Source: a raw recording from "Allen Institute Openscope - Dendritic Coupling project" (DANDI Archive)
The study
The authors image apical dendrites and cell bodies of pyramidal neurons in mouse visual cortex, to ask whether their coupling depends on how well visual input matches predictions. Mice were habituated to Gabor sequences and natural movies, whose patterns were violated in later sessions.

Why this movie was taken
It is one of many recordings, not chosen for what it shows, and may be uneventful. Awake head-fixed female mouse 655580 (Rbp4-Cre;Camk2a-tTA;Ai93, 106 days), free to run; area PM; GCaMP6f in layer 5 pyramidal neurons, brighter when calcium rises. Two planes simultaneously: left, nominal 16 um, aimed at apical dendrites; right, nominal 359 um, aimed at cell bodies. Contrast is fixed but separate per panel; bright cells can ghost across panels. Authors motion-corrected and denoised it; 3 raw frames averaged per frame, about 0.31 s apart, 0 to 50.12 s of a longer session. Scale not recorded. Forward movies: 'Touch of Evil' 0.7-9.7 s, 'flower' 10.7-19.7 s, 'Touch of Evil' 20.7-29.7, 30.7-39.7 and 40.7-49.7 s; 1 s blanks between. Running (cm/s, 2.5 s means): 39 35 31 27 13 18 34 19 24 34 40 35 28 27 7 9 -1 0 0 0.

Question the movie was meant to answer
How does calcium signal in each plane behave over time during familiar forward movies and changes in running, and do the planes vary together?

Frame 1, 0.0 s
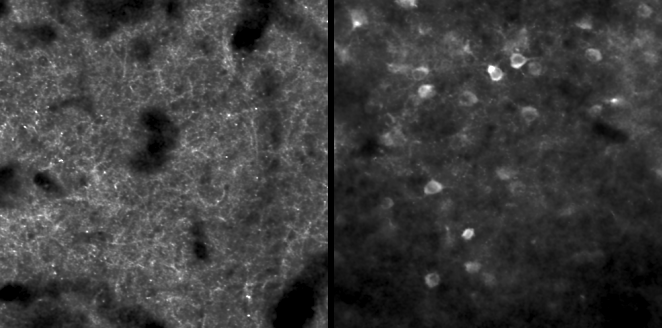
Layer 5 pyramidal neurons of visual area PM are caught here at two levels: their somata in the deep plane, and, near the pial surface, the layer 1 zone where their apical tufts branch. From other work, tufts receive feedback and neuromodulatory input while basal dendrites and soma collect much of the local and feedforward drive. Back-propagating spikes and dendritic calcium spikes can link the two compartments, and GCaMP6f reports the calcium entry either produces. The recording asks whether tuft and somatic calcium rise together as familiar movies play and running changes.

At this moment the mouse is running fast, about 39 cm/s, and the first movie has not yet started, so any activity now is not driven by that clip. The superficial plane is a dense felt of thin processes and bright puncta, probably tuft branches and spines, perhaps with labelled axons, interrupted by unlabelled blood vessels. The deep plane holds scattered somata, many with dim nuclei because GCaMP is largely kept out of them, and a few with a proximal process. A handful are much brighter than their neighbours, but one frame cannot separate high calcium from strong expression. No dendrite can be traced to its soma, so coupling can be judged only at population level.

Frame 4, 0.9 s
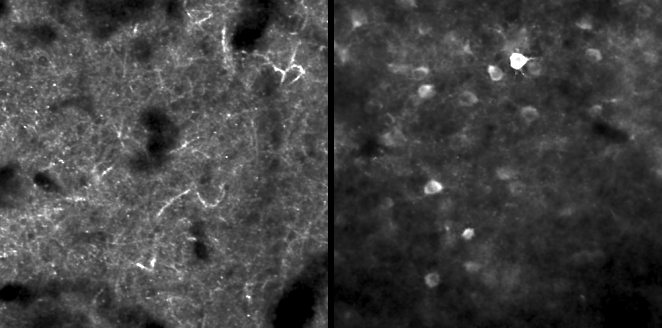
Calcium has now surged in both compartments within about a third of a second. One branched tuft segment beside the large vessel and one soma in the deep plane both rise by 0.6 s, and by 0.9 s that soma is far brighter, its nuclear shadow lost and short proximal dendrites showing, probably from a burst of spikes. A second soma, deeper in the field, climbs with it. Several more superficial branches then light up along visible stretches rather than at single spines, which favours regenerative events, either back-propagating bursts or dendritic calcium spikes, over isolated synaptic input. They may belong to one tuft or several, and a shared parent with either bright soma is only a guess.

Most other somata barely change, so this is sparse recruitment, not a population-wide rise. The soma next to the first active one dims, suggesting that part of its earlier brightness was decaying calcium. The movie starts at 0.7 s, so the first rises come too close to onset to be attributed to it; fast running or spontaneous activity could also explain them.

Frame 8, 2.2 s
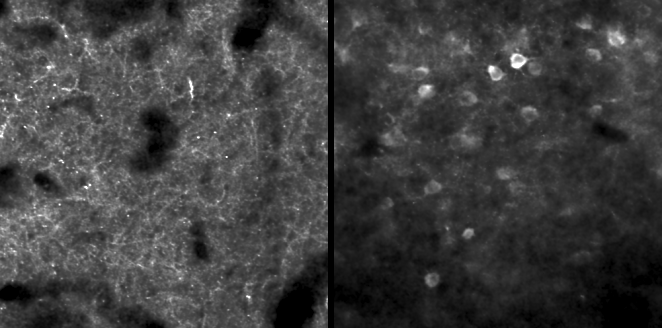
The first calcium event is being cleared as a second, different set of processes becomes active. The superficial branches stay bright until 1.3 s, then most collapse together by 1.6 s, and the branched segment beside the large vessel is nearly gone by 1.9 s. The brightest soma declines more slowly and regains its nuclear shadow while still bright. Thin dendrites have a high surface-to-volume ratio, so pumps can clear calcium quickly; continued spiking could also prolong the somatic signal. A second soma, deeper in the field, fades mostly by 1.3 s, so decay differs between cells too.

At 1.9 s a previously faint soma near the field's edge begins to rise, and by 2.2 s it is brighter, as is the neighbour of the first active cell. Only at 2.2 s do a short dendritic segment and scattered branches elsewhere light up. This near-coincidence fits coupled activity but does not show shared parentage. The movie is now 1.5 s in, so a visual contribution is possible, though fast running remains an alternative.

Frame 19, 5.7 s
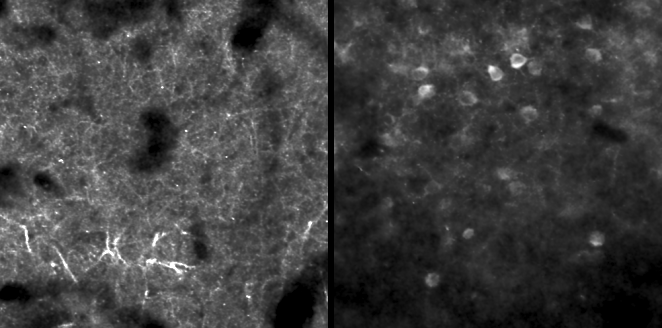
One set of superficial branches now fires twice, which suggests the segments belong to a single tuft or to a few strongly co-driven ones. Dark at 2.8 s, the scattered forks and straight segments are lit together by 3.5 s, have mostly faded by 4.4 s and are at baseline at 5.0 s. By 5.7 s they return brighter, with extra branches joining, including one near the field's edge. Recurrence across separate stretches again favours regenerative events, with the second probably a stronger burst or dendritic spike that spread further.

The somata follow different timings. A corner soma brightens only around the first event; the neighbour of the first active cell peaks at 5.0 s, when these branches are quiet, and a deep soma starts rising by 4.4 s and stays bright. None clearly tracks both dendritic events, so the parent soma may lie outside the imaged plane. Running stays fast and the clip continues, so neither state alone explains the on-off pattern.

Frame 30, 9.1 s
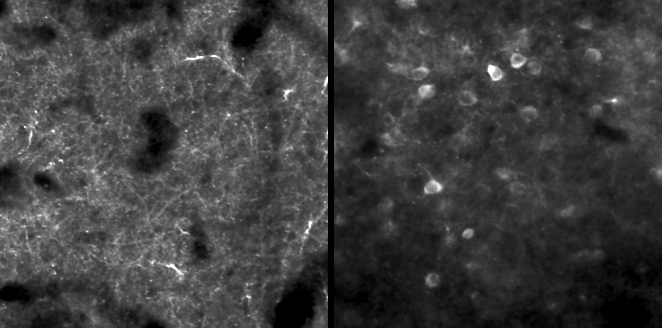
Different groups of layer 5 dendrites now become active in turn, with a quiet gap between. The branches lit at 5.7 s are nearly at baseline by 6.3 s, when segments beside two vessels and elsewhere have risen and a deep neuron flares with its dendrites visible. These segments fade by 6.9 s, as a straight segment and a small fork brighten briefly; both had also fired in the first event near 1 s, so the same branches can be recruited again within seconds. Superficial calcium is low from 7.6 to 8.5 s, then a new set lights up by 8.8-9.1 s, including edge segments from the 5.7 s group but not its forks. That partial recurrence suggests several tufts, or branch-restricted activation of one.

Somata do not share the gap. The deep soma that accompanied the branches at 5.7 s has faded by 6.6 s, and at 7.9-8.5 s a different cell close beside it brightens together with two other small somata while the imaged branches stay quiet. The two planes therefore need not vary together; the tufts of these cells may lie outside the field. Two somata surge with the branches at 9.1 s, a coincidence without proven linkage. Running slows only modestly and the clip continues, so changing network input or intrinsic bursting probably sets this turnover.

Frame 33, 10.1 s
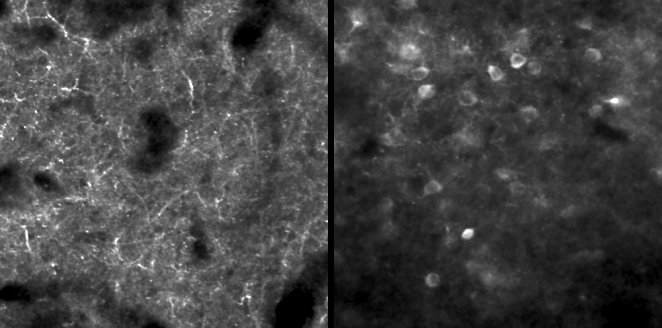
The layer 5 population swaps active members again across the end of the clip, with calcium falling in one group as it rises in another. The branches lit at 9.1 s have mostly cleared by 9.5 s, and a short segment beside a vessel then peaks at 9.8 s and is fading by 10.1 s. The two somata that surged with the 9.1 s branches decline more slowly, nearing baseline only by about 10.1 s, while a small deeper soma and a cell beside a dark vessel brighten strongly from 9.5-9.8 s.

At 10.1 s a long branched dendrite, forks and a straight segment light up, and a blurred glow appears abruptly in the deep plane, probably a neuron just out of focus. Both planes thus gain activity about 0.4 s after the movie stops. An offset response is possible, but the straight segment and apparently some of these forks also fired at 2.2 s, well inside the clip, and the somatic rises began before offset. Running is slowing around now as well, so spontaneous recurrence or a change of state remain as likely.

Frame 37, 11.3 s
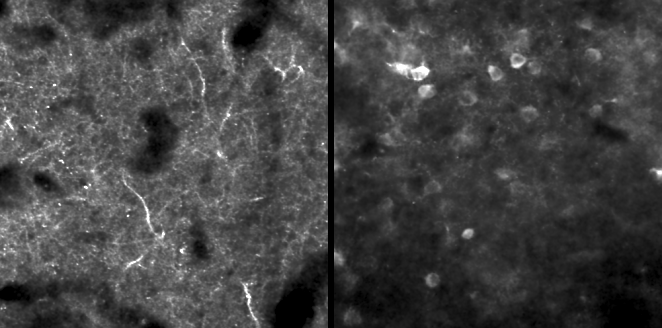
Layer 5 calcium switches quickly between groups again: one dendritic set clears as another fires just after the "flower" clip begins at 10.7 s. The branches recruited after the previous clip strengthen to a peak at 10.4 s, before onset, then mostly collapse by 10.7 s. By 11.0 s other branches are bright: a long curved dendrite, a looping fork, and segments elsewhere, including beside a large vessel. The fork and the vessel segment are the ones that fired around the first clip's onset at 0.6-1.3 s, whereas the long curved dendrite was at most weakly active then. All stay lit at 11.3 s along continuous stretches, again suggesting regenerative dendritic calcium entry.

A previously dim soma surges with them at 11.0 s, probably bursting, as does a structure at the field's edge. The elongated cell touching that soma peaks only at 11.3 s, so these neighbours are not simply synchronous. The soma that fired with the fork at 0.9 s stays near baseline, so the fork need not be its tuft. Meanwhile the out-of-focus glow and the cell beside the dark vessel fade.

A second firing of the same branches next to a clip onset, with different content, fits a general onset response. The sharp slowing of running, to about 13 cm/s on average, and spontaneous bursting remain alternatives.

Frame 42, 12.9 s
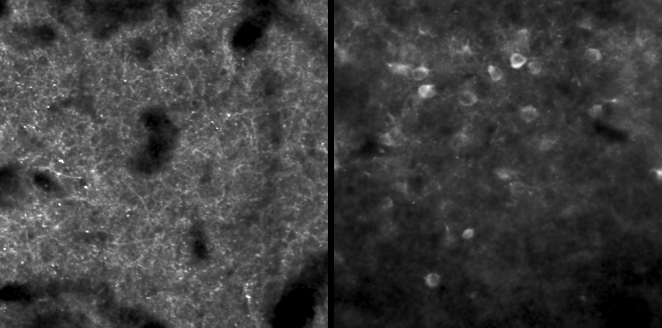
Layer 5 activity does not persist as the "flower" clip continues: the group that fired near its onset shuts off, and only small local events follow. Calcium in the superficial branches collapses almost everywhere between 11.3 and 11.7 s, leaving faint remnants in the long curved dendrite and the segment beside the large vessel. The bursting soma also drops sharply by 11.7 s and regains its nuclear shadow, but it and the elongated cell touching it fade only gradually afterwards, consistent with slower clearance in the larger cell body. The edge structure stays bright, so the deep plane does not switch off together.

At 12.3 s a small branched process near the small vessels lights up, with a segment at the field's edge; both are fading by 12.6 s, as a thin process beside one vessel becomes visible. A blurred deep glow appears at 12.3-12.6 s and weakens by 12.9 s, possibly an out-of-focus neuron.

The transient fits an onset response, but bursts before the clip ended similarly, and running remains slow.

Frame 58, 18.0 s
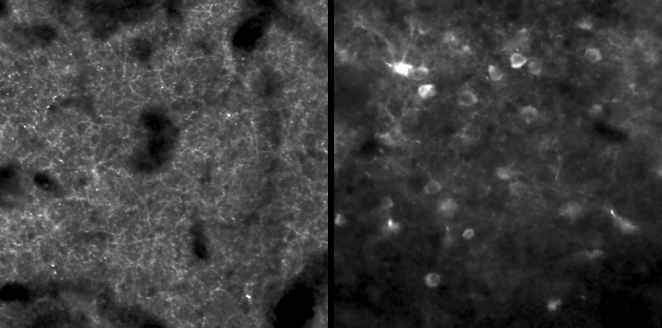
Layer 5 activity moves from scattered, brief events to a broad somatic recruitment that the superficial plane does not share. By 13.9 s segments beside the small vessels and an oblique dendrite are active, along with one bright soma and a blurred one. By 14.5 s these branches have faded, and the forks last seen at 3.5 and 5.7 s light up again with a separate branch near the edge. That branch remains active at 15.4 s, when the soma beside the first active cell peaks; the deep soma that accompanied the forks at 5.7 s has returned too. By 17.0 s the superficial branches are mostly quiet.

From 17.7 s the elongated cell of the touching pair surges, and by 18.0 s calcium fills its radiating dendrites, probably during a strong burst. Among the other somata that brighten are the small cells active together at 7.9-8.5 s. They now fire about 7.3 s after this clip's onset, much as they fired 7.2-7.8 s after the last one, so the sequence is repeating on the clip cycle even though the content has changed. Many neighbours stay steady, which argues against a focus shift.

In primary visual cortex nearly all tuft events also appeared in the soma, but about 40% of somatic events faded before the tuft [PMC6974354], so spikes here may not have invaded layer 1 effectively; tufts outside the field are the alternative. Running averaged 34 cm/s from 15 to 17.5 s without raising superficial calcium overall.

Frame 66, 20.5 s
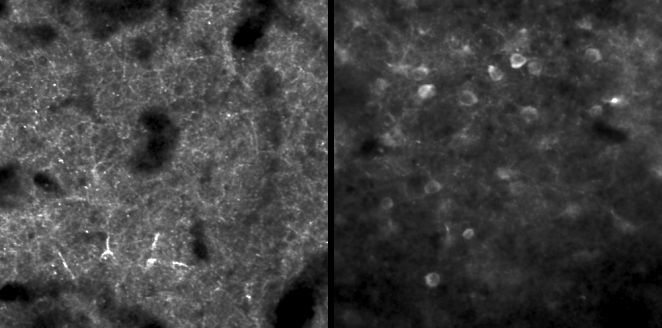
The layer 5 somatic burst ends before the superficial plane fires, so the two planes again take turns with different elements. The elongated cell is still bright at 18.3 s, when the blurred neuron with visible dendrites that fired at 6.3 s flares again. The neuron has mostly faded by 18.9 s, while the elongated cell has only fallen to about half; superficial branches typically halve within a frame, so clearance is slower in this cell body, or weak spiking prolongs it.

By 18.9 s a curved dendrite beside a vessel and edge segments are lit. They persist at 19.2 s, when a few more branches join, then largely collapse by 19.5 s. This is the set that fired at 9.1 s, and the two ring-shaped somata that brightened with it then strengthen again now. A compact cell beside the dark vessel stays bright from 19.5 to 20.2 s, just as it followed these branches at 9.5-10.4 s. The order of recruitment late in this clip therefore repeats the previous one about 10 s later, despite different content.

At 20.5 s the forks seen at 3.5, 5.7 and 14.5 s light up during the blank, before the next clip. Clip onset cannot have driven that; a delayed offset response, anticipation or spontaneous bursting remain possible.

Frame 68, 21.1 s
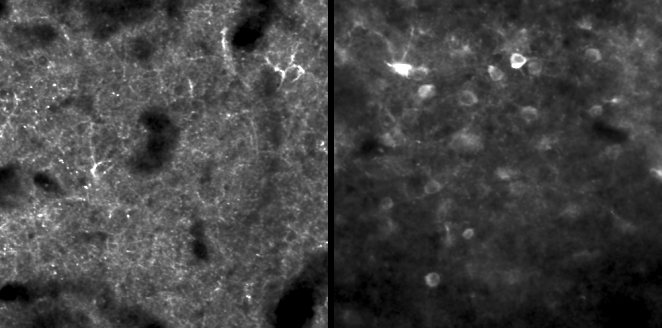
Layer 5 calcium passes to another group as "Touch of Evil" returns at 20.7 s. The forks active in the blank are fading by 20.8 s, when the looping fork, the segment beside the large vessel and the deep edge structure light up. By 21.1 s a separate branched dendrite near the small vessels joins them. The elongated cell, only partly up at 20.8 s, now surges, its processes filling with calcium, probably during a burst, and the ring-shaped soma that fired first in the recording brightens too.

The looping fork and the vessel segment have now fired next to all three clip onsets, at 0.6-1.3, 11.0-11.3 and 20.8-21.1 s, the last two with the edge structure and the elongated cell, again lagging the fork by about one frame. The ring-shaped soma joined them at 0.9 and 21.1 s but not at 11.0 s. Recurrence across different clips and running speeds (about 39, 13 and 24 cm/s) favours a general onset response or network drive tied to the clip cycle. The varying partners argue that the fork does not simply report any one of these somata. The elongated cell's touching partner stays dim this time, and its own 18 s burst came mid-clip without broad superficial activation, so coupling is not obligatory.

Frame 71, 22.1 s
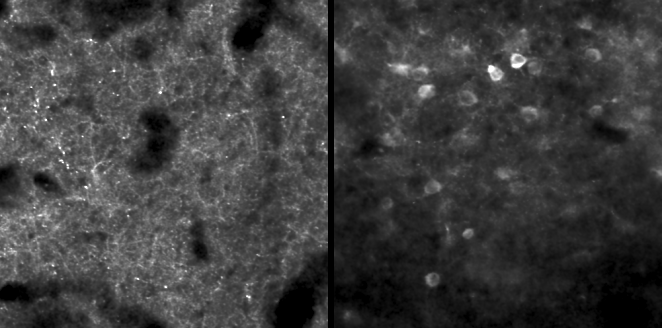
The layer 5 group recruited around the return of "Touch of Evil" shuts off within about a second, as different somata rise without a broad dendritic event. The looping fork has lost about half its calcium by 21.4 s and is near baseline by 21.8 s. The branched dendrite near the small vessels is still at its peak at 21.4 s and falls one frame later, and a short separate segment flickers on at 21.4 s. The elongated cell holds its peak to 21.4 s, then dims steadily but remains above its surroundings at 22.1 s, probably because clearance is slower in the soma or weak spiking continues.

One ring-shaped soma peaks at 21.4 s; its neighbour surges only at 22.1 s, when the superficial branches are mostly quiet. Rows of puncta there brighten by 21.8-22.1 s, perhaps spines or axonal varicosities, without filling a continuous dendrite.

This brief time course again resembles the response near "flower" onset, but the late soma shows that somatic activity can rise without visible tuft recruitment.

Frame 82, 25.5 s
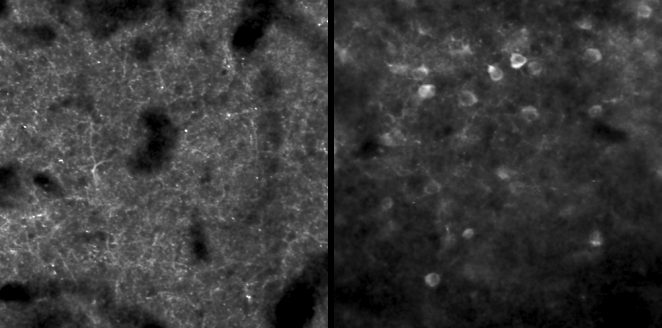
Layer 5 dendrites fire two brief, separate events mid-clip, while somata keep their own timing. The rows of puncta dim together by 22.7 s and are mostly gone by 23.3 s without filling a shaft, which fits varicosities of one or a few co-active axons, though clustered spines remain possible. At 23.0 s calcium fills the branched dendrite near the small vessels, already active at 21.1-21.4 s; it is declining by 23.3 s and has largely faded by 24.0 s. At 24.6-24.9 s the forks and straight segments that fired at 3.5, 5.7, 14.5 and 20.5 s light up again, then vanish by 25.5 s, probably another regenerative event in the same tuft or co-driven group.

The deep soma that was active with these forks at 5.7 s and again near 15 s reappears with them now and stays bright at 25.5 s. It is silent during other firings of the forks, at 3.5 and 20.5 s, so shared input is at least as likely as shared parentage. Its three appearances fall 4.3-4.5 s after clip onset, once in a different clip, which again points to activity tied to the clip cycle. Meanwhile the neighbour of the first active cell declines gradually, a process beside the dark vessel flares at 23.3-24.0 s, and a far-corner soma brightens at 25.5 s. Running has risen to about 34-40 cm/s without sustained recruitment in either plane, so speed alone does not set activity here.

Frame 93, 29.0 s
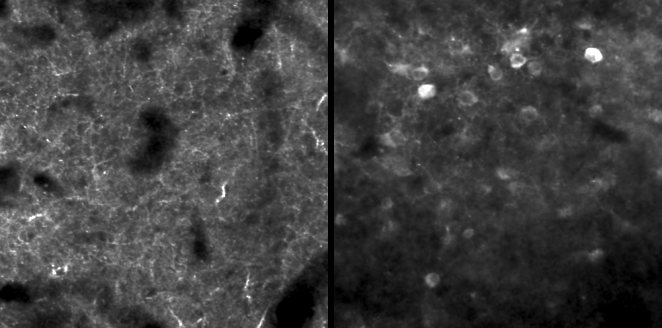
Layer 5 activity now alternates between planes, and part of its timing repeats from the earlier clips. At 26.2 s calcium fills the long branched dendrite near the small vessels together with the forks that fired at 24.9 s, probably a regenerative event, while the neighbour of the first active cell and a blurred cell beside the touching pair brighten. Most branches have faded by 26.8 s, when a different soma is active. At 27.7 s the elongated cell surges while the superficial branches stay quiet, as they are at 28.4 s, again showing somatic activity without visible tuft recruitment. The same small somata that brightened at 7.9-8.5 s, and around 18 s, rise with it at 27.7-28.7 s, about 7-8 s after clip onset as before. That recurrence, in a clip with the same title and in one with a different title, makes drive tied to the clip cycle more plausible than my earlier notes allowed.

By 29.0 s separate segments and edge branches light up as one soma loses its nuclear shadow, probably in a burst; shared parentage is unproven. This resembles the 9.1 s event only in timing: neither the branches nor the bursting soma are the ones active then. Running stays fast, about 35-40 cm/s, so speed alone does not explain the pause.

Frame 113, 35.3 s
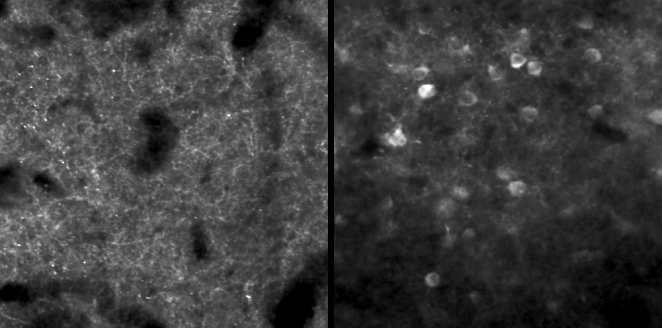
Layer 5 tufts fire only short, separate events now while somata keep firing in turn, so the planes are loosely related at most. The branches lit at 29.0 s have cleared by 29.9 s, as the soma active with them drops. A curved fork that began to fill at 29.6 s, around the end of the clip, peaks at 29.9 s in the blank. After the clip returns at 30.7 s the looping fork that fired next to the three earlier onsets stays dark. Instead a long straight segment and several other branches light up at 31.5 s, about 0.8 s in, with two blurred deep somata, and clear by 32.2 s. If there is an onset response, its members have changed.

The compact soma near the touching pair bursts at 30.9-31.2 s and again from 33.4 s. A blurred corner neuron and a soma below the ring-shaped pair flare at 31.8-32.2 s and fade by 33.1 s, then one of the pair loses its nuclear shadow at 34.0 s, probably in a burst, with tufts nearly quiet. Rows of superficial puncta brighten by 34.4 s without filling shafts, again suggesting axonal varicosities, but at 34.7 s some dendritic segments join, as a deep soma and a cell beside the dark vessel surge. By 35.3 s puncta and segments are dark, and both somata are declining. This somatic recruitment comes near a slowing of running, but it is too sparse to assign to it.

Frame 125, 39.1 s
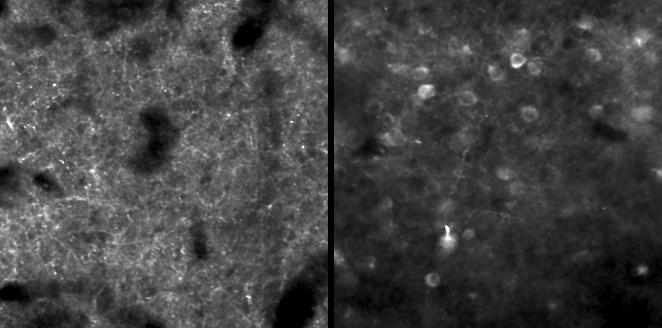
Layer 5 activity in this third showing does not repeat the earlier sequence, and the mouse has slowed to about 7-9 cm/s. At 35.6-35.9 s superficial segments, some of them active at 31.5 s, fill with calcium as a blurred deep soma flares; the segments are gone by 36.3 s and tufts stay mostly quiet until 38.8 s. The deep edge structure brightens at 36.9-37.2 s, mid-clip, so it does not need a clip onset. Around 38 s, where the elongated cell and several small somata fired in the earlier clips, the elongated cell is silent and the others are at most faint. Activity tied to clip timing has therefore weakened, although the title is the same; the change of running state could be one reason.

The small capped soma surges by 38.5 s, probably bursting, with its thick process. Thin beaded processes, faint at 37.8 s, brighten with it and may be its dendrites; they fade by 39.1 s while the soma stays bright, consistent with faster clearance in thin branches. A short process beside the dark vessel brightens without its adjacent soma, so local calcium entry, or another neuron's process, is possible.

At 39.1 s the superficial mesh brightens broadly, with edge branches and many puncta, and the deep background rises with it. These are not the branches of the 9.1 or 29.0 s events, so the shared clip time is no evidence for a movie-locked tuft response.

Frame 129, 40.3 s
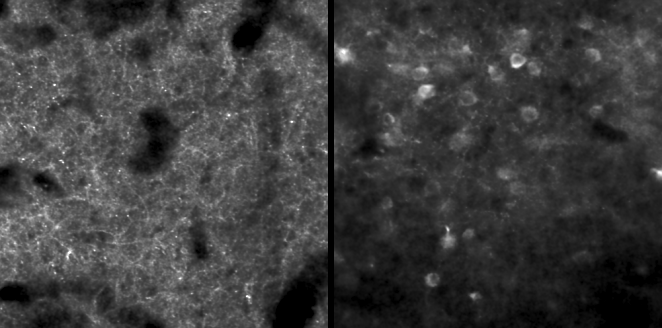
Layer 5 activity swells broadly in both planes as the clip ends and the mouse comes to a stop, then changes hands. At 39.4 s, before the 39.7 s offset, many superficial puncta and short stretches are lit and the diffuse signal of both planes peaks, probably summed calcium in many fine processes, though shared brain movement or blood-volume changes could contribute. The edge branches lit at 39.1 s fade as a forked dendrite near the opposite edge stays filled at 39.4-39.7 s, then clears by 40.0 s. The capped soma declines steadily and several other somata fade by 39.7 s. At 40.0 s an edge soma surges with a short process showing, probably in a burst, while tufts are quiet and a small deep soma brightens. By 40.3 s a small superficial fork, one that also fired at 3.5 and 16.1 s, lights up clearly.

Activity has now appeared in all four blanks, but with different members each time, and some, such as this fork and the set seen at 20.5 s, also fire inside clips. An offset response is therefore only weakly supported, and the halt in running is an alternative here. The deep edge structure, active after the 10.7 and 20.7 s onsets and mid-clip near 37 s, brightens at 40.3 s before the next clip, so clip onset is not required for it.

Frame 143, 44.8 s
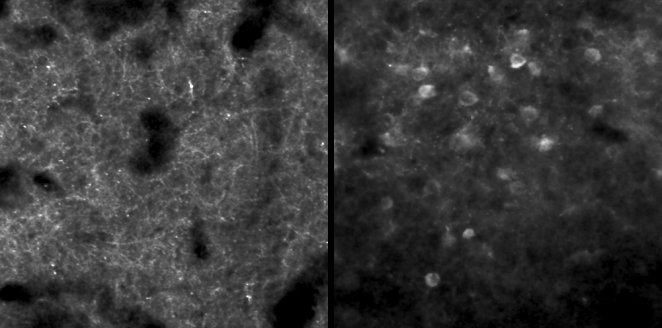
Layer 5 dendrites now show the broadest event so far, in a mouse that has stopped running. Calcium already fills long branches and forks between the small vessels in the frame at 40.7 s, as "Touch of Evil" returns, and peaks at 41.0 s with separate stretches elsewhere, probably through regenerative entry in one large tuft or several co-driven ones. It has halved by 41.3 s and is near baseline by 41.6 s. Fast running is therefore not required for strong tuft activation. The rise comes within one frame of onset, too close to separate a visual response from a spontaneous burst, and these are not the branches that fired next to the first three onsets.

No imaged soma shows a comparable surge, although two brighten modestly at 41.0-41.3 s. In primary visual cortex almost all tuft events were also seen in the soma [PMC6974354], so the parent cell or cells probably lie outside the imaged plane. The deep edge structure, already brightening before onset, is still up at 41.0 s and has faded by 41.9 s, when a small round soma flares instead.

The superficial plane then stays mostly quiet until the straight segment seen at 2.2 and 10.1 s lights up at 44.8 s, alongside a deep soma and a blurred neighbour. Immobility might contribute to this lull, but similar pauses occurred during running.

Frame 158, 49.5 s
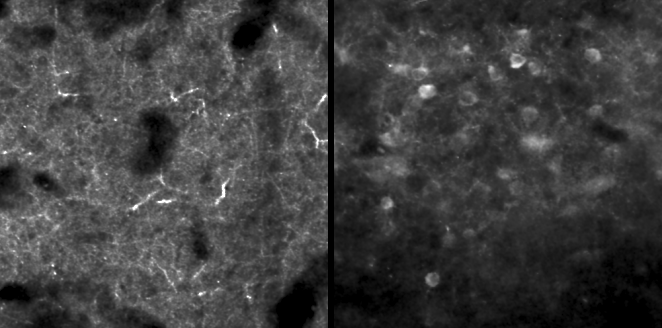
Layer 5 tufts end their lull with another broad event while the mouse stays still, so immobility is unlikely to have caused the quiet. Dendrites are silent at 45.4-46.3 s, 4.7-5.6 s into the clip, and the diffuse signal of both planes falls to its lowest so far. At 47.3 s the soma active at 44.8 s flares again with faint stretches beside a vessel; by 47.9 s it is fading as an oblique dendrite and a fork light up, then largely clear by 48.5 s. The elongated cell and two of the small somata brighten with them at 47.6-47.9 s, 6.9-7.2 s after onset. Each of these had fired, some only weakly, at about this point in the first three clips, so a little of the earlier clip-timed pattern returns without running.

By 49.5 s calcium fills many separate branches, probably through regenerative entry in several co-driven tufts. A small soma brightens and diffuse glows appear in the deep plane while sharp somata stay sharp, suggesting neurons just out of focus; these are possible parents, though unproven.

About 8.8 s into the clip, this event shares some branches with the one at 29.0 s, 8.3 s into the second showing, but not with those at 9.1 or 39.1 s. Two matches among four showings are weak evidence for movie-locked tuft input, and spontaneous bursting remains possible.

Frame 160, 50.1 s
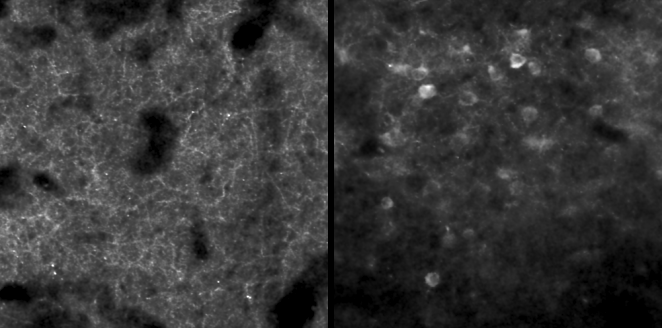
The layer 5 tufts end their broad event as one, clearing calcium from nearly all branches within about 0.6 s. The segments beside the vessels, the forks and the edge branches all dim by 49.8 s and are close to baseline by 50.1 s. This parallel decay fits one brief, shared episode of regenerative entry followed by fast clearance in thin processes.

In the deep plane the diffuse glows are still strong at 49.8 s and much weaker at 50.1 s, while the brightest sharp somata barely change. That lag fits slower clearance in cell bodies of out-of-focus neurons and makes coupling with the tufts plausible, though parentage remains unproven.

The decline is already evident 0.1 s after the clip ends, so offset probably did not cause it. By 50.1 s no new sustained element has appeared, which weakens my earlier offset-response suggestion, although the recording stops 0.4 s into the blank. Overall, the planes sometimes vary together, but only partly, and neither running nor clip boundaries fully explain when.

